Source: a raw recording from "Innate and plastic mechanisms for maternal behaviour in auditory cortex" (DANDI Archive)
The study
Isolated mouse pups emit ultrasonic distress calls, and virgin females can come to retrieve pups while co-housed with a mother and litter. The authors imaged calcium in excitatory or inhibitory neurons of the auditory cortex of female mice during pure tones, pup calls and altered calls, and asked how much sensitivity to calls is innate and how experience and oxytocin shape it.

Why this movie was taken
It is one of many recordings in the collection and was not picked for what it shows. It is in vivo two-photon imaging of the left auditory cortex of mouse EV38 (C57BL/6), a co-housed virgin female. A calcium indicator (type not recorded) is in excitatory neurons; a cell brightens as calcium rises with firing. Pup calls morphed in tempo (changed interval between syllables) were played, but sound times are not stored, so no brightening can be tied to a sound. One grey panel, about 0.26 s per frame, 0 to 59.14 s, an excerpt (raw frames 609-842 of 2020). Running mean of 3 frames (0.8 s) blurs fast changes; slight smoothing, fixed contrast, gamma 0.7. No correction for motion or bleaching, so shifts of the tissue can mimic or hide signals. Scale not recorded; the view may be rotated or mirrored.

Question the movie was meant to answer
Do excitatory neurons in the auditory cortex of a pup-experienced female respond to calls of different tempo, and if so which cells and how?

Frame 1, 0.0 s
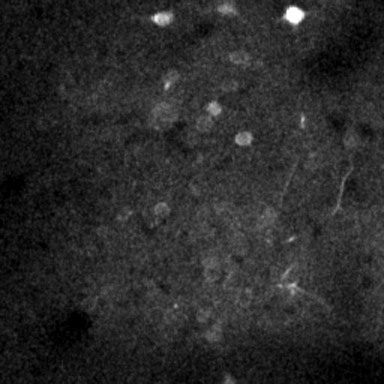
The system is a patch of auditory cortex in a living, pup-experienced virgin female, where excitatory (pyramidal) neurons receive sound-driven input from thalamus and neighbouring cortex. When such a cell fires, calcium enters through voltage-gated channels and binds the indicator; brightness climbs quickly and decays over roughly a second, as buffers and pumps clear the calcium. Local inhibition normally keeps firing sparse, so in other studies any one sound drives only a minority of these cells. The experiment asks whether calls with stretched or shortened gaps between syllables still recruit them, which would show how broadly experienced cortex accepts call tempo.

At this moment most of the population looks quiet: many somata are faint, several of them rings with darker centres, as expected when the indicator stays out of the nucleus. A few cells stand out, two of them much the brightest, along with a paired group of moderately bright somata. Thin processes, probably dendrites or axons, cross the plane, and one branched bright structure may be a small cell or a dendritic branch point. Dark gaps are probably blood vessels, which exclude indicator and shadow tissue below. One frame cannot separate firing from high indicator expression or a calcium-loaded, unhealthy cell; only later changes can.

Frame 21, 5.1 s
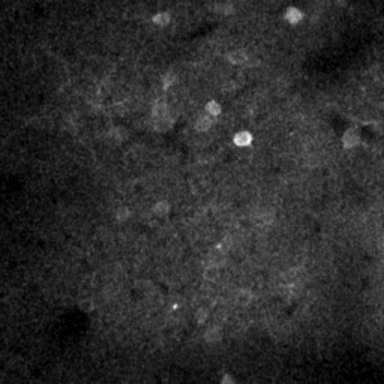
The two brightest neurons are coming down from earlier activity as their calcium is cleared. One dims mostly within the first second or two and is rising again at the end, while the other fades over the full five seconds, slower than a single brief transient and probably the tail of a strong burst. Their fading makes fixed high expression or chronic calcium loading a poor explanation for their initial brightness.

The thin processes act on a shorter timescale. One long neurite fades within a second; the branched structure dims, flares again near 1.5 s together with a straight neurite above it, then declines. These are probably brief dendritic or axonal calcium transients, though slight focus drift could also hide such thin structures.

Between 4.6 and 5.1 s a ring-shaped soma more than doubles its signal, while the pair's upper member rises by about half and the lower member stays flat, so the cells are recruited unequally. A soma beside a probable vessel and fine neurites elsewhere also brighten, suggesting a shared network event, although a focus shift could contribute.

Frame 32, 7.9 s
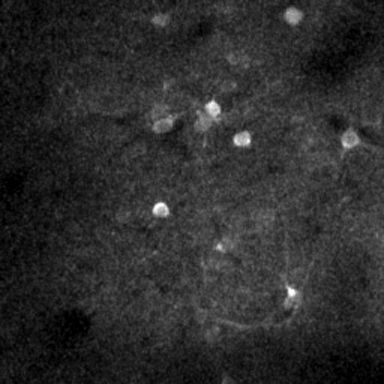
The network passes through two bursts of activity with a lull between them, and different neurons lead each one. In the first, the ring-shaped soma climbs to its peak by about 5.6 to 6.1 s. The upper-edge soma that faded first at the start fires again with it, peaking near 5.9 s, as do the vessel-side soma, a small cell above the pair and a bright spot in the middle of the patch. By 6.7 s the neurites have mostly faded and these cells are declining, the vessel-side soma still well above rest. The ring soma's slower decline probably reflects stronger firing and a larger calcium load.

From 7.4 s a second group rises: a previously faint soma becomes one of the brightest, the upper member of the pair brightens, and the vessel-side soma and mid-patch spot join again. At the site of the earlier branched structure, a second bright spot beside a faint soma lights up with a long curved process, probably a dendrite or axon filling with calcium.

Tissue shifts slightly at 7.4 s, so focus may contribute to newly visible neurites and a flattened soma. Yet the ring soma keeps fading as others rise, favouring cell-specific firing. Shared input, sensory or spontaneous, could recruit these overlapping ensembles.

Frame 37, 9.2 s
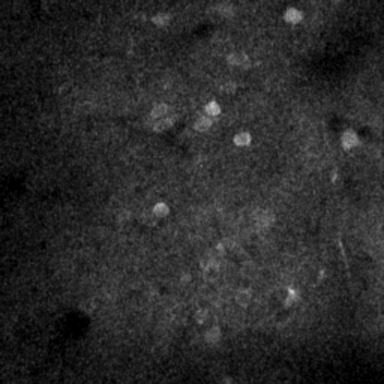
The second burst is ending: the brightest somata decline together, with no new strong somatic transient, as firing probably drops and calcium is pumped out or sequestered. The upper member of the pair and the other two brightest cells dim progressively but still stand above their neighbours at 9.2 s, whereas the long curved process is nearly gone by 8.7 s. Thin neurites have a large membrane area for their volume, so they can clear calcium faster than somata, and the bright spot beside the curved process outlasts it.

Not everything fades. From about 8.7 s a straight neurite segment and small spots emerge below the vessel-side soma, and faint rings with dark centres become clearer near the curved process. Weak activity is possible, but the vessel-side soma loses its visible processes and the flattened soma changes outline, so a focus shift probably contributes to these changes, and to some of the neurite fading. This weakens the case that the flattened soma's earlier appearance was firing.

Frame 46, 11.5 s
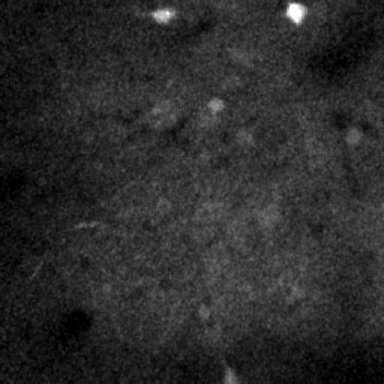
A third group of neurons takes over as the second ensemble winds down. Two somata at the upper edge rise sharply, one nearly reaching its maximum by 10.0 s and the other a few tenths of a second later. Both stay bright to 11.5 s, so repeated spiking probably keeps calcium entering. A thin process running from the brighter soma appears from 9.7 to 10.2 s, then fades while the soma stays bright. It is probably a dendrite clearing calcium faster, or slipping out of focus. A tapered structure at the lower edge brightens alongside them, suggesting shared drive across the patch.

Meanwhile the upper member of the pair, its neighbour and the vessel-side soma dim steadily, consistent with calcium clearance. The tissue drifts over the same seconds: faint rings blur and new neurite segments emerge far from the active somata, so part of this dimming is probably defocus. Opposite changes in different cells still favour selective firing, though tempo preference cannot be read from them.

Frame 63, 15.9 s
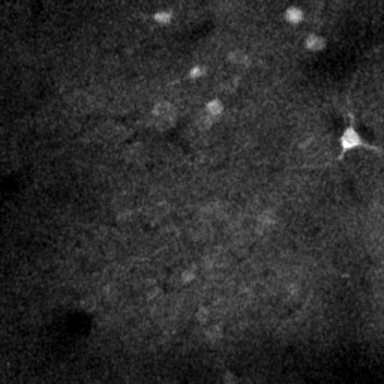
A fourth burst begins after about three seconds in which the previous ensemble winds down. From 11.5 to 13.8 s the two upper-edge somata and the tapered lower structure dim, and only the pair's upper member shows a small, brief rise near 13.5 s, so firing has probably dropped while calcium is cleared. The vessel-side soma then goes from barely visible at 14.3 s to rivalling the brightest cell by 15.1 s, and it is still climbing and clearly the brightest at 15.9 s, its third recruitment. Its soma and proximal dendrites are bright together, and a longer thin process is clear by 15.9 s. This pattern suggests a strong, continuing spike burst, with back-propagating action potentials opening dendritic calcium channels.

Recruitment is staggered: a soma near the upper vessel is faintly up at 14.3 s and peaks at 15.1 s, while a small soma with a fine process rises mainly by 15.9 s. Shared input could reach these cells with different delays, or they may fire independently.

The upper member of the pair brightens modestly, but nearby rings also sharpen, so refocusing may contribute. Focus alone cannot easily explain the vessel-side soma, which was already faintly in plane.

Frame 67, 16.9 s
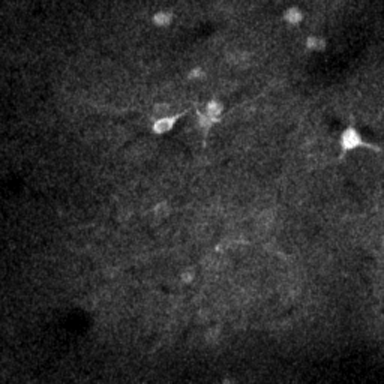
A new pair of neighbouring neurons joins the network while the vessel-side soma goes on gaining calcium, so its burst is not yet over. An oval soma beside the pair emerges at 16.4 s and becomes one of the brightest cells by 16.9 s. Its rim is bright and its nucleus dark, as expected when cytosolic calcium rises around a nucleus that excludes indicator. The rise spans about three frames, so frame averaging may be smearing a more abrupt spike burst. Its process, probably a dendrite, lights up with it.

The pair's lower member follows from 16.6 s, revealing several short processes, while its upper partner has risen only modestly. The mid-patch spot seen in the first two bursts brightens again, now with a curved neurite arching away from it. This is a different site from the spot and curved process of the second burst, but shared input may still be recruiting these cells together.

The vessel-side cell's long process and the small soma's fine process fade as these neurites emerge. Because the soma itself is still rising, a focus shift probably contributes to that loss, alongside faster dendritic clearance.

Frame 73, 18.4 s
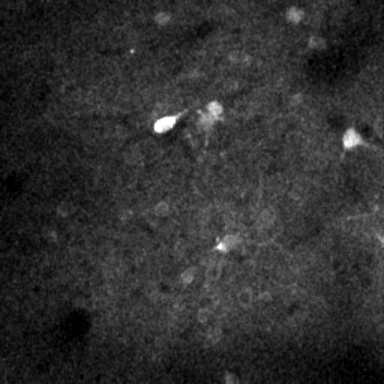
The oval neuron keeps firing hard, probably with repeated spikes adding calcium faster than it can be cleared. Its soma climbs until about 17.4 to 17.9 s, becoming the brightest cell in the patch, and has only begun to soften by 18.4 s. Its dark nucleus disappears by 17.4 s; clipping of this very bright cell or glow from cytosol above and below could explain that, so it need not mean calcium or indicator entered the nucleus.

The pair's upper member now fires too. It nearly doubles from its 15.9 s level to a peak near 17.7 s, after its lower partner, which tops out near 17.4 s and then weakens. The vessel-side soma peaks near 17.2 s and dims as its process fades.

In the middle of the patch, the curved neurite peaks near 17.2 to 17.4 s and is lost by 18.2 s. The bright spot at its end instead flares a second time by 18.4 s as the soma beside it emerges, so this cell is probably firing again.

Faint rings sharpen nearby and the tissue shifts slightly, so defocus probably contributes to the neurite losses. Refocusing alone does not readily explain the oval cell's strong, sustained rise.

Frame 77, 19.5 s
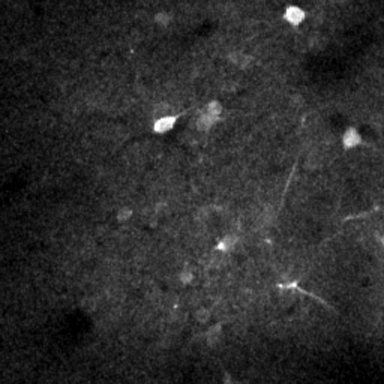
The upper-edge soma near the large vessel starts a new calcium transient as the previous burst winds down. It was already in plane and only modestly bright through 18.9 s, then climbs steeply at 19.2 and 19.5 s with its outline nearly unchanged, so renewed spiking explains it better than focus does. It is one of the two upper-edge cells active near 10 s, now recruited again.

The oval neuron is finally losing calcium: it softens and its darker centre begins to return by 19.5 s, supporting clipping or out-of-plane glow as the reason its nucleus vanished. The vessel-side soma and both members of the pair also dim.

Deeper in the patch, the branched structure with its tapering process emerges from about 18.9 s and brightens, together with the long straight neurite that lit up with it near 1.5 s. The return of the same two fibres together suggests a repeated dendritic or axonal transient, which may share the upper soma's drive. However, nearby faint rings blur and the pair's short processes disappear over the same second, so a focus shift probably contributes.

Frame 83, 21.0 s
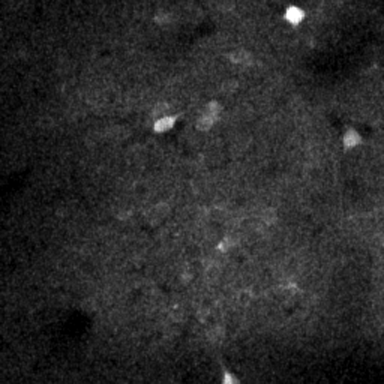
The upper-edge soma keeps its calcium high, and the tapered cell at the lower edge joins it, so two members of the third ensemble are probably being recruited again. The upper soma reaches its brightest level by about 19.7 s and stays there to 21.0 s, probably through repeated spiking, though clipping would hide further change. The lower cell rises only from about 20.2 s, roughly a second after the upper one started. As it brightens, its soma tapers into a thin process, perhaps a pyramidal cell's apical dendrite. Neighbouring somata barely move sideways, so sliding into view is an unlikely cause. The delay fits staggered shared input, but also independent firing.

The oval neuron and the vessel-side soma keep dimming as calcium is cleared. The straight neurite is lost by about 20.2 s and the branched structure fades steadily while the upper soma stays bright, which weakens the earlier idea of shared drive. Fast dendritic clearance or a focus shift could explain both losses.

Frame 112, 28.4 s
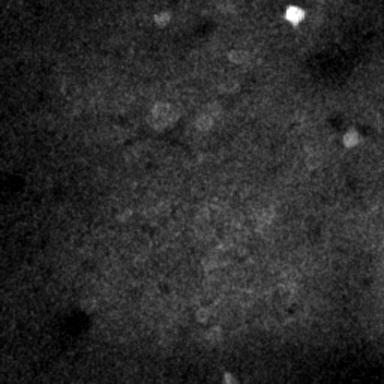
A burst near 23.6 s recruits part of the second ensemble again. The pair's upper member rises first, then the vessel-side soma brightens with its proximal processes and the mid-patch spot flares with small neurite fragments. A third cell at the upper edge lights up with an arching process, peaking near 23.8 s. The vessel-side soma, the pair's upper member and this spot also rose together in the second burst, so the recurring grouping favours shared input, sensory or spontaneous. Brief refocusing may help reveal the fine structures, but the oval cell and the lower-edge cell dim over the same period, so it cannot explain the whole pattern.

The upper-edge soma farther from the large vessel, almost at rest at 23.0 s, fires in two steps, first to about 23.8 s and then to a plateau from 25.3 to 26.1 s, before declining. Its partner near the large vessel does the reverse, dimming to 26.9 s and then firing abruptly to a peak near 27.9 s. The two cells active together near 10 s are therefore not locked to each other. The spot is nearly gone by 25.9 s, while the vessel-side soma clears its calcium more slowly.

The oval neuron fades to a faint ring by 24.6 s, its dark nucleus visible again, and later is barely distinct from its neighbour. That slow return probably reflects a large calcium load.

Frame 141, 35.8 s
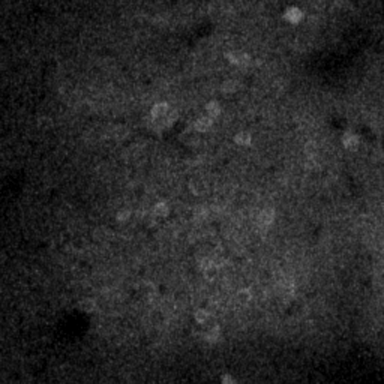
The network moves through two overlapping phases while the upper-edge soma near the large vessel unloads its calcium. That cell falls steadily from its peak near 27.9 s but is still the brightest at 35.8 s, so clearance is slow or occasional spikes keep adding calcium.

The first phase is mainly in fine processes and at the edges. The branched-structure site flares with short neurites from 29.7 s, peaking near 30.2 s. The tapered lower-edge cell fires again by 31.0 s, this time without the near-vessel soma, as a small structure at the upper edge lights up. At 32.3 s long branching processes join deeper in the patch, one following the course of the second burst's curved process, and they are mostly lost by 33.3 s. These may be brief dendritic or axonal transients, though refocusing could help reveal them.

Somata then take over. The pair's upper member brightens by 32.3 s and again with the two ring-shaped somata that led the first and second bursts. All three climb to a peak near 34.1 s, then dim by 35.8 s. Focus may have sharpened the rims initially, but the rings stay resolved as they fade and other nearby somata change little, favouring near-synchronous firing, perhaps from shared input.

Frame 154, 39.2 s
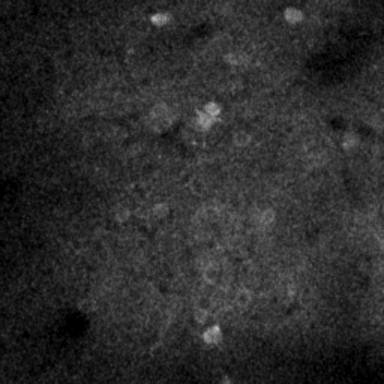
A strong burst recruits the pair of touching neurons after a brief lull. Through 36.9 s the ring-shaped somata from the last phase keep clearing calcium. The other upper-edge soma, one of those active near 10 s, fires first, rising by 37.4 s. By 38.1 s both members of the pair are bright, and short, thick processes and long, thin ones radiate from the lower member, resembling its activation near 16.9 s. This is probably a spike burst invading the dendrites, although glow from one bright cell may contaminate the other.

The long processes largely vanish by 38.7 s and the descending one is reduced to faint spots by 39.2 s, while the somata dim more slowly. This again fits faster dendritic clearance, perhaps with some focus shift. Both the mid-patch spot and the spot at the branched-structure site flare with the pair near 38 s, and the ring soma deeper in the patch brightens weakly. All of these rose with the pair in the second burst too, which supports shared input. Between 38.7 and 39.2 s a soma near the lower edge brightens abruptly, with its outline already in plane, so late, cell-specific firing is likely.

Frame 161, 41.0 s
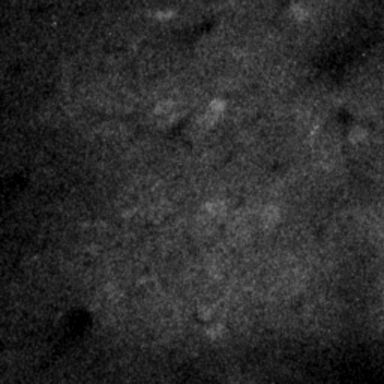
The burst is ending as calcium is cleared, but the tissue also moves in depth, so the decline cannot be read as calcium alone. The late-firing soma near the lower edge stays bright to 39.7 s, then drops sharply by 40.5 s. Both upper-edge somata fade too, and the pair's lower member loses more signal than its upper partner, which remains the clearest cell at 41.0 s.

Focus change is a strong contributor. Faint resting rings dissolve along with the active cells, somata shift together, and the vessel gaps beside the vessel-side soma change shape, which calcium cannot cause. Movement of the animal or slow brain displacement probably carried the plane slightly out of these cells.

Short neurites appear beside the pair and at the far edge by about 39.7 to 39.9 s and are gone by 40.5 s; beaded spots then emerge near the vessel-side soma. These may be brief axonal or dendritic transients, but different fibres crossing the shifting plane fit equally well. No soma clearly starts a new transient.

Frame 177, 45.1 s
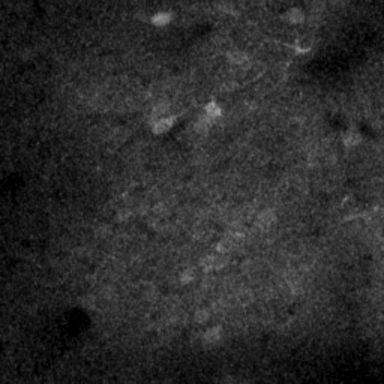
The patch becomes active again after a lull of about two seconds, with different cells recruited one after another. The upper-edge soma farther from the large vessel brightens by 43.0 s, peaks near 43.3 s and is only partly faded at 45.1 s, so some spiking may continue. Its outline was already in plane at 42.2 s, which favours calcium entry over refocusing. A small soma in the lower half rises with it, peaks near 43.8 s and keeps most of its gain over its surroundings at 45.1 s, although its outline changes as the tissue moves, so its time course is uncertain.

By 43.8 s branched processes light up beside the large vessel, while another neurite appears at the far edge. By 45.1 s the vessel-side branches meet at a bright rim where the soma near the upper vessel fired around 15 s, so they are probably that cell's proximal dendrites. They outlast many earlier neurite events, so repeated activity or drift into plane are both possible.

At 45.1 s the pair's upper member and a neighbouring soma, probably the oval neuron, brighten together, suggesting shared input. The tissue shifted sideways just before, so the beaded spots newly visible in the lower half are weaker evidence of firing, whereas the soma beside the other vessel barely changes.

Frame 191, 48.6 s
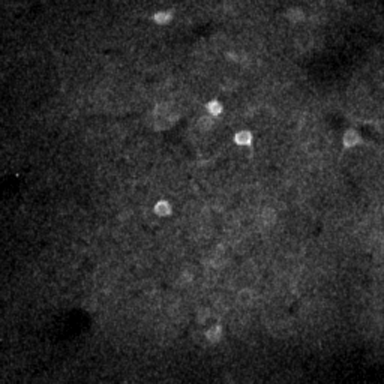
The network produces one strong single-cell response, then a near-synchronous burst. The pair's upper member is the lone standout first: its calcium climbs to a peak near 46.1 to 46.3 s and then falls slowly, while the touching lower member stays faint, arguing against shared focus change or spillover. The neighbouring soma, probably the oval neuron, dims instead, so their joint start did not last.

The branches beside the large vessel fade by about 46 s and leave a ring-shaped soma rim that is itself faint by 47 s, supporting the view that they are one cell's dendrites. Other neurites disappear as faint rings emerge, so depth drift probably contributes alongside calcium clearance. The soma near the lower edge that fired late in the 39 s burst fires again, peaking near 47.4 s and already dimming at 48.6 s, while the tapered lower-edge cell stays at rest.

The burst follows. The ring soma beside the pair appears as a thin ring at 48.1 s and is intensely bright by 48.6 s, with a short process, probably a proximal dendrite. The second ring soma deeper in the patch and the vessel-side soma jump together with it, as the two ring somata did near 34 s, while the upper-edge soma farther from the large vessel recovers. Other resting cells barely change, favouring firing, perhaps from shared input, sensory or spontaneous. Dark nuclei remain in both ring somata, consistent with nuclear exclusion of the indicator.

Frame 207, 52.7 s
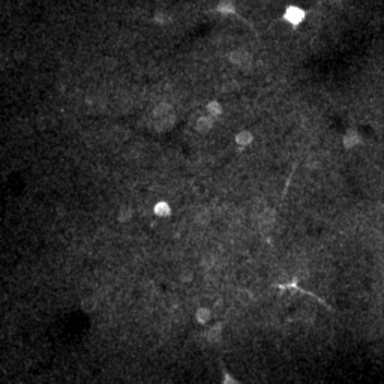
The patch moves from one burst into another, and the ring soma deeper in the patch takes part in both. Through 49.9 s the burst cells clear calcium. Then the upper-edge soma near the large vessel jumps from faint to clipped by 50.7 s and stays there, probably through repeated spiking, with thin processes lit beside it at the onset. The tapered lower-edge cell rises with it, as in earlier bursts, which favours shared input over independent firing, while the other upper-edge soma fades.

The ring soma re-fires from 50.7 s, losing its dark nucleus at its 51.5 to 52.0 s peak, probably through clipping or out-of-plane glow. The third upper-edge cell, active near 23.8 s, lights up with two arching processes by 51.5 s, then dims.

Fine processes follow in a familiar order. A long neurite below the vessel-side soma and a short one above it are bright from 50.4 to 51.2 s, as at 0 s. About two seconds later the branched structure flares with its tapering process and the straight neurite, as near 1.5 s and again near 19.5 s. Their lag argues against simple simultaneous drive with the upper-edge soma, but fits staggered input to separate fibres. Faint rings sharpen too, so a depth shift may contribute to these thin structures.

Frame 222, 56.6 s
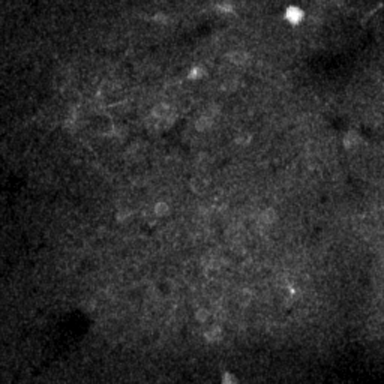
The second burst runs down over about three seconds, then new activity appears. The ring soma deeper in the patch clears its calcium steadily from 52.7 s. By 56.6 s it is a faint ring with its dark nucleus back, supporting clipping or out-of-plane glow as the reason the nucleus vanished. The pair's upper member and the soma beside the pair dim too, while the upper-edge soma near the large vessel stays clipped to about 55.6 s and then softens only slightly, probably through continued spiking or a larger calcium load. One cell goes against the trend: the soma near the lower edge that fired at 39 and 47 s fires again, peaking near 53.8 s. The straight neurite is lost by 54.0 s and the branched structure collapses between 53.3 and 54.8 s, again faster than most somata.

At 56.6 s a soma above the pair lights up with scattered neurites to one side, and the bright spot at the branched-structure site flares. This spot also flared in the second burst and near 38 s, then with the pair; it now flares without the vessel-side soma or pair, so that grouping is not fixed. Shared input remains possible. Resting rings change texture then, so a depth shift may help reveal the neurites.

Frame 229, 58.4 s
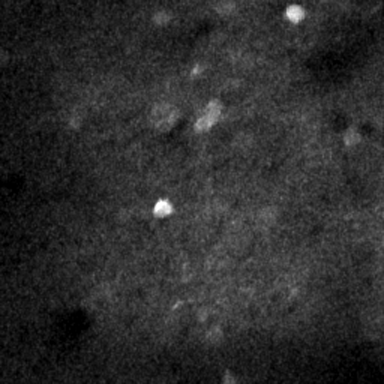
A last burst passes from fine processes to somata, recruiting cells one after another. The branching neurites brighten together to 56.8 to 57.1 s and are mostly gone by 57.9 s, as the soma above the pair and the bright spot fade. Their joint rise and fall looks like a brief calcium transient in one arbor, though a depth shift may also reveal and hide fibres.

The lower of two touching somata, probably the pair, then fires: its ring sharpens at 57.1 s, is bright by 57.3 s and peaks near 57.9 s. Its upper partner rises only as it fades, so the two seem separately recruited, despite some possible spillover.

The ring soma deeper in the patch, probably the cell active near 51 s, climbs from 57.9 s to near-clipping at 58.4 s, filling in its dark nucleus and showing short stubs, probably proximal dendrites. It was already in focus, and resting rings blur as it brightens, so firing explains its rise better than refocusing. Defocus may speed the lower partner's decline.

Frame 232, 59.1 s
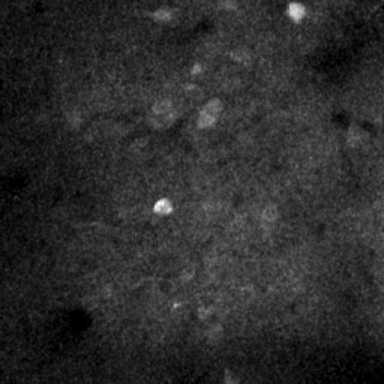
The last burst is ending: firing has probably dropped, and calcium is being cleared from the cells that just responded. The ring soma deeper in the patch slips back from near-clipping by 58.9 s, and patchy darker areas return inside it while its short stubs fade, so its filled-in nucleus was probably glare or out-of-plane glow. Both members of the pair dim together, and a boundary between them becomes clear. The upper-edge soma near the large vessel loses about an eighth of its signal, continuing a steady decline, so it is now mainly clearing calcium, though slowly.

A depth shift probably contributes. Faint resting rings and thin neurites sharpen while the vessel-side soma blurs. The other upper-edge soma brightens modestly by 59.1 s with thin processes on either side, so weak firing and refocusing are both possible.

Across the excerpt, recurring but flexible groups of excitatory neurons fired. Without sound times, neither call responses nor tempo preference can be assigned to them.

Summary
Excitatory neurons in this patch of auditory cortex fired sparsely, in bursts carried by overlapping but changing groups of cells. Spikes open voltage-gated channels, calcium enters and the indicator brightens; pumps and buffers then clear it. Processes fell to half their rise in about 0.5 to 1 s, somata in about 0.8 to 3.6 s. Cells rose together more than expected when their time courses were shifted independently, although shared tissue motion may add to this. Two upper-edge neurons were brightest at 0 s and active again near 10 s. The vessel-side neuron fired strongly from about 15 s, its proximal dendrites bright with it (15.9 s frame), and peaked near 17.2 s; the oval neuron peaked near 17.5 s. The upper-edge neuron near the large vessel was bright from 19.5 to 21 s, at 28.4 s and from 50.7 s, but faint at 45.1 s. The touching pair fired together near 38 to 39 s. The ring soma deeper in the patch fired near 8, 34, 48.9, 51.7 and 58.5 s. Lulls separated several bursts. Tissue drift, clearest near 41 s, makes fine processes and weak changes less certain than strong somatic rises.

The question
The movie does not answer the question. It shows that individual excitatory neurons in a pup-experienced female fire strongly and repeatedly during a session in which calls of varied tempo were played. Clear cases are the vessel-side soma at 15.9 s, the upper-edge soma at 28.4 s compared with 45.1 s, and the ring soma at 59.1 s compared with its faint state at 28.4 s. Sound onsets and tempos are not stored, so each rise could be a call response, spontaneous firing or a change of behavioural state. The changing groups do not rule out sound drive, because repeats of one sound can activate differing ensembles in auditory cortex (PMC12685297). No cell can be called tempo-selective or tempo-tolerant, and any effect of experience would need comparison with naive females.

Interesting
1. The upper-edge soma near the large vessel and the distant tapered lower-edge cell rose together near 10, 20 and 50.5 s, and weakly near 27.5 s. Their rises matched better than in any circular time shift tested, which could mean shared input. Confidence is moderate: the second rise lagged by about a second, and the lower cell also fired without a matching rise near 31 s. Sound-aligned traces, in silence and during calls, would test it.

2. The touching pair fired together near 38 s, but the upper member fired alone near 46 s and the lower one led near 57 s. Neighbours may therefore receive different inputs. Confidence is moderate, given possible spillover. Source-separated traces aligned to sounds would test it.

3. The upper-edge soma near the large vessel stayed clipped for about five seconds after 50.7 s and was still bright at 59.1 s. Repeated spiking followed by slow clearance is likely, but calcium loading is possible; confidence is low to moderate. Targeted electrical recording during imaging would separate these.

4. Fine processes lit at 0 s, then others at 1.5 s, and the same two sets returned in that order at 50.7 and 52.7 s. A repeated input sequence is possible, but two cases are few and focus may help reveal fibres; confidence is low.

